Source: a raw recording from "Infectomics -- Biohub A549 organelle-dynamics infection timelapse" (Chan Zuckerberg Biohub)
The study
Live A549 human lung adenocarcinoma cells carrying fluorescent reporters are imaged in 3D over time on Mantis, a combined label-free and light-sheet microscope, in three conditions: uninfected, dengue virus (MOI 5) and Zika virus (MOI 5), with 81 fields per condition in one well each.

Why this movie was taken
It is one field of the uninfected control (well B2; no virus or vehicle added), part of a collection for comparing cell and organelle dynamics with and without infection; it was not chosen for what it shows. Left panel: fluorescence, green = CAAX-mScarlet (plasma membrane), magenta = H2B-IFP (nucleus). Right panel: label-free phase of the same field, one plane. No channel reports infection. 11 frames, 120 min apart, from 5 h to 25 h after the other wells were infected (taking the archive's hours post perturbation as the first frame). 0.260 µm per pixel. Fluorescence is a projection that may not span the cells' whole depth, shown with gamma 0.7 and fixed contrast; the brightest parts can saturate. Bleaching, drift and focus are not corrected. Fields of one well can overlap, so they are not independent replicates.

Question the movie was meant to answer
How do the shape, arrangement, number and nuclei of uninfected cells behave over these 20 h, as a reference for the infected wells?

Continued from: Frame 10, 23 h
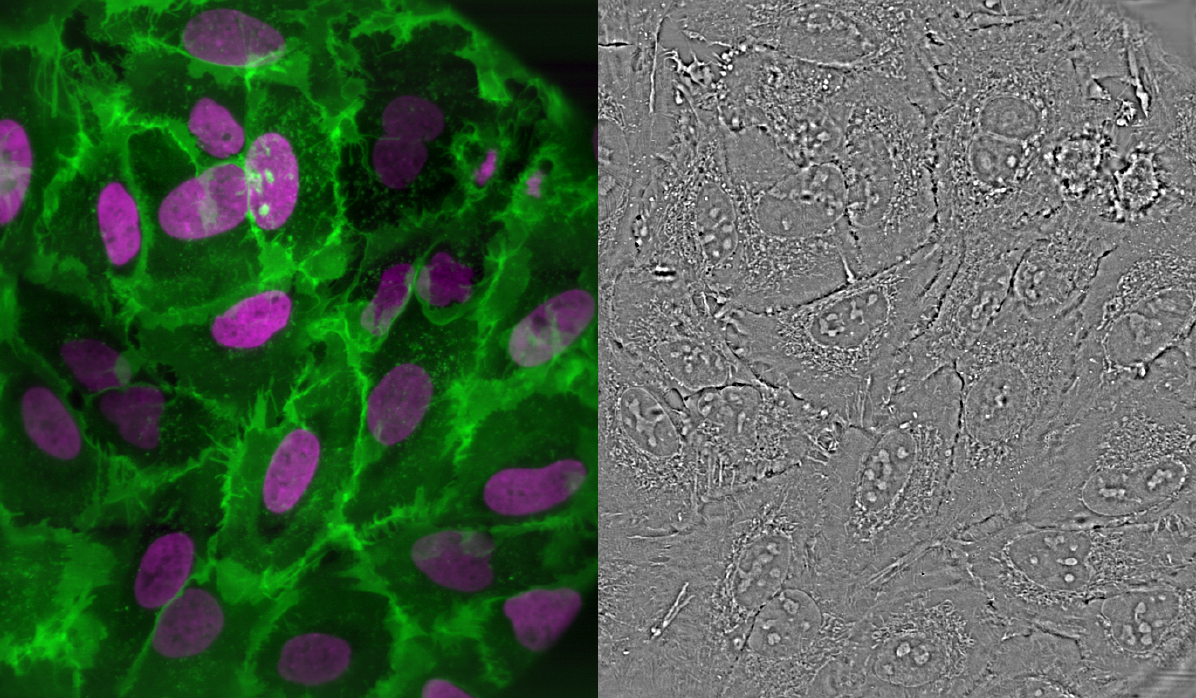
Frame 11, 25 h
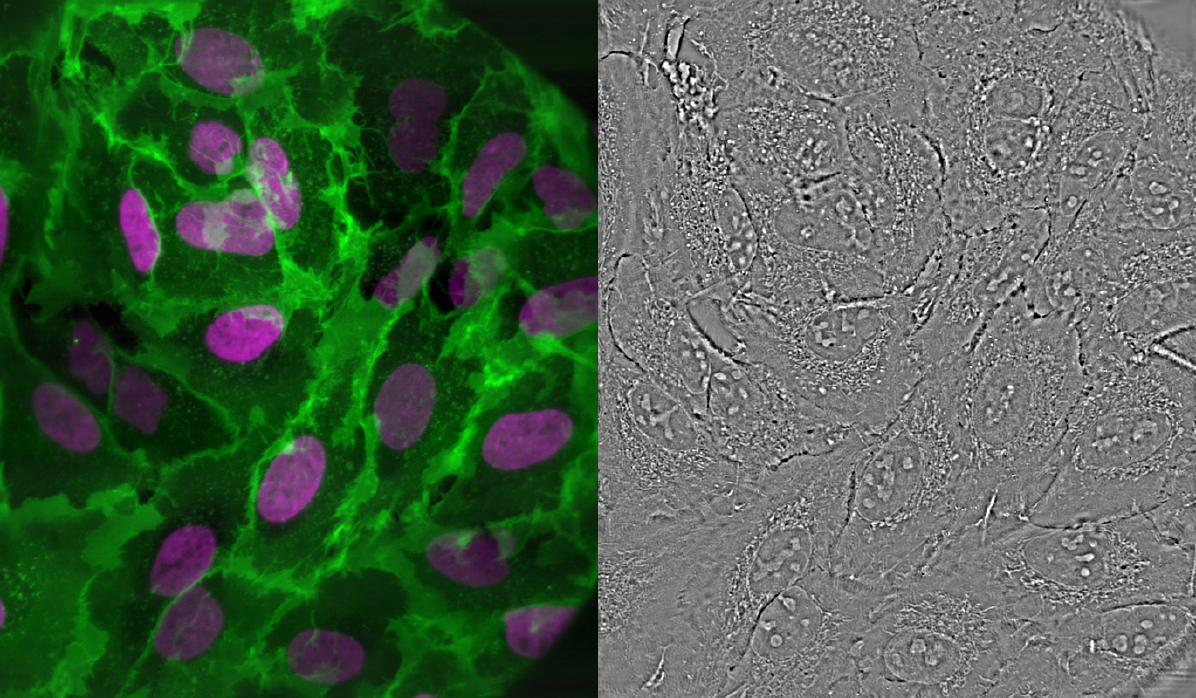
The upper-right division passes the respreading test: both refractile bodies are gone, and two irregular nuclei with open chromatin and visible nucleoli lie about 20 µm apart in flattened cells. They are the likeliest daughters: their combined H2B is close to what the parent held at 21 h, and the other nucleus at the field edge is still there. No nucleus is now condensed.

The sisters right of centre are drawing apart, with a gap between them and neighbouring membrane apparently overlapping each nucleus. Contact inherited from division is therefore being remodelled by neighbours. Gaps beside the dim sisters on the left have reopened, so closure here is dynamic too. In the crowded upper-left group, CAAX-rich folds cross the nuclei and one nucleus has become indented, probably squeezed by overlapping cells.

The putative binucleate pair has stayed together for all 20 h. As a reference, this field shows that repeated division, transient gaps, overlap and nuclear distortion all occur without virus, while no death was confirmed.

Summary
Uninfected A549 cells keep remodelling their sheet by crawling, spreading and exchanging contacts, while repeated divisions add cells. Actin and adhesion, which probably drive these movements, are unlabelled. At 5 h the cells are loosely connected, with bare substrate between groups. Through 11 h, lamellae narrow gaps and overlap neighbours, and no nucleus shows condensed chromosomes. Divisions then follow one another. A cell rounded at 13 h has become two by 15 h, still joined by a beaded bridge, while a large nucleus beside it is replaced by two smaller ones in the same interval. At 17 h there is a clear telophase, and a second pair of probable daughters replaces the H2B-bright nucleus. Another probable pair appears on the left at 21 h, while a rounded cell right of centre is followed by two respread cells at 23 h. The probable telophase near the upper right at 23 h has respread by 25 h. Divided cells thus re-form interphase nuclei and flatten within about two hours. The sheet ends nearly closed, with gaps still opening and closing.

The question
This movie answers partly. Shape and arrangement are well shown: cells spread, slide, overlap and reverse local detachments (7–11 h and 15–19 h). Nuclei are mostly smooth ovals with nucleoli, but can taper, indent or lobe without infection (5, 15 and 23–25 h). Visible nuclei rise from roughly 20 to 25, including those cut by the edges; about seven divisions are likely, all from 13 h on. In most, the daughters together carry about the parent's H2B, which supports the pairing; the edge-cut parent at 15 h could not be tested. Migration across the borders prevents a true growth rate, and two-hour intervals can hide a whole mitosis. No death is confirmed. Rounded mitotic cells can lose most of their projected H2B (13 and 21 h), so a missing nucleus here should not be scored as death. One field cannot establish the well's normal range or an infection difference.

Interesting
First, the putative binucleate cell keeps its nuclei paired for 20 h without dividing, while several neighbours divide. It may carry a doubled genome and be arrested, or simply lie between divisions. Binucleation is fairly likely; arrest is speculative, since human fibroblasts made binucleate without drug damage were reported not to arrest in G1 (PMC554097). Three-dimensional membrane imaging, DNA content, a FUCCI reporter and p21 staining would test this.

Second, sharp-edged CAAX patches cross nuclei, notably at 11 and 25 h, sometimes with indentation. Neighbours probably overlap, so contact inhibition of locomotion may be incomplete. Overlap is likely; compression by it is less certain. Full-depth stacks of mixed-colour cells, with Rac or myosin inhibition, could separate crawling from squeezing.

Third, at 15 h probable sister nuclei already lie about 37 and 47 µm apart, and several are lobed before smoothing by 17 h. Lobing probably reflects nuclear reassembly around uneven chromosome masses. The wide separation may reflect fast respreading: activated Ras speeds respreading and lets daughters leave the mother's footprint in MCF10A cells (PMC7614879), and A549 cells carry KRAS G12S (PMC7926983). That link is only a guess. Imaging every few minutes with lamin and tubulin markers, with and without MEK inhibition, would test it.

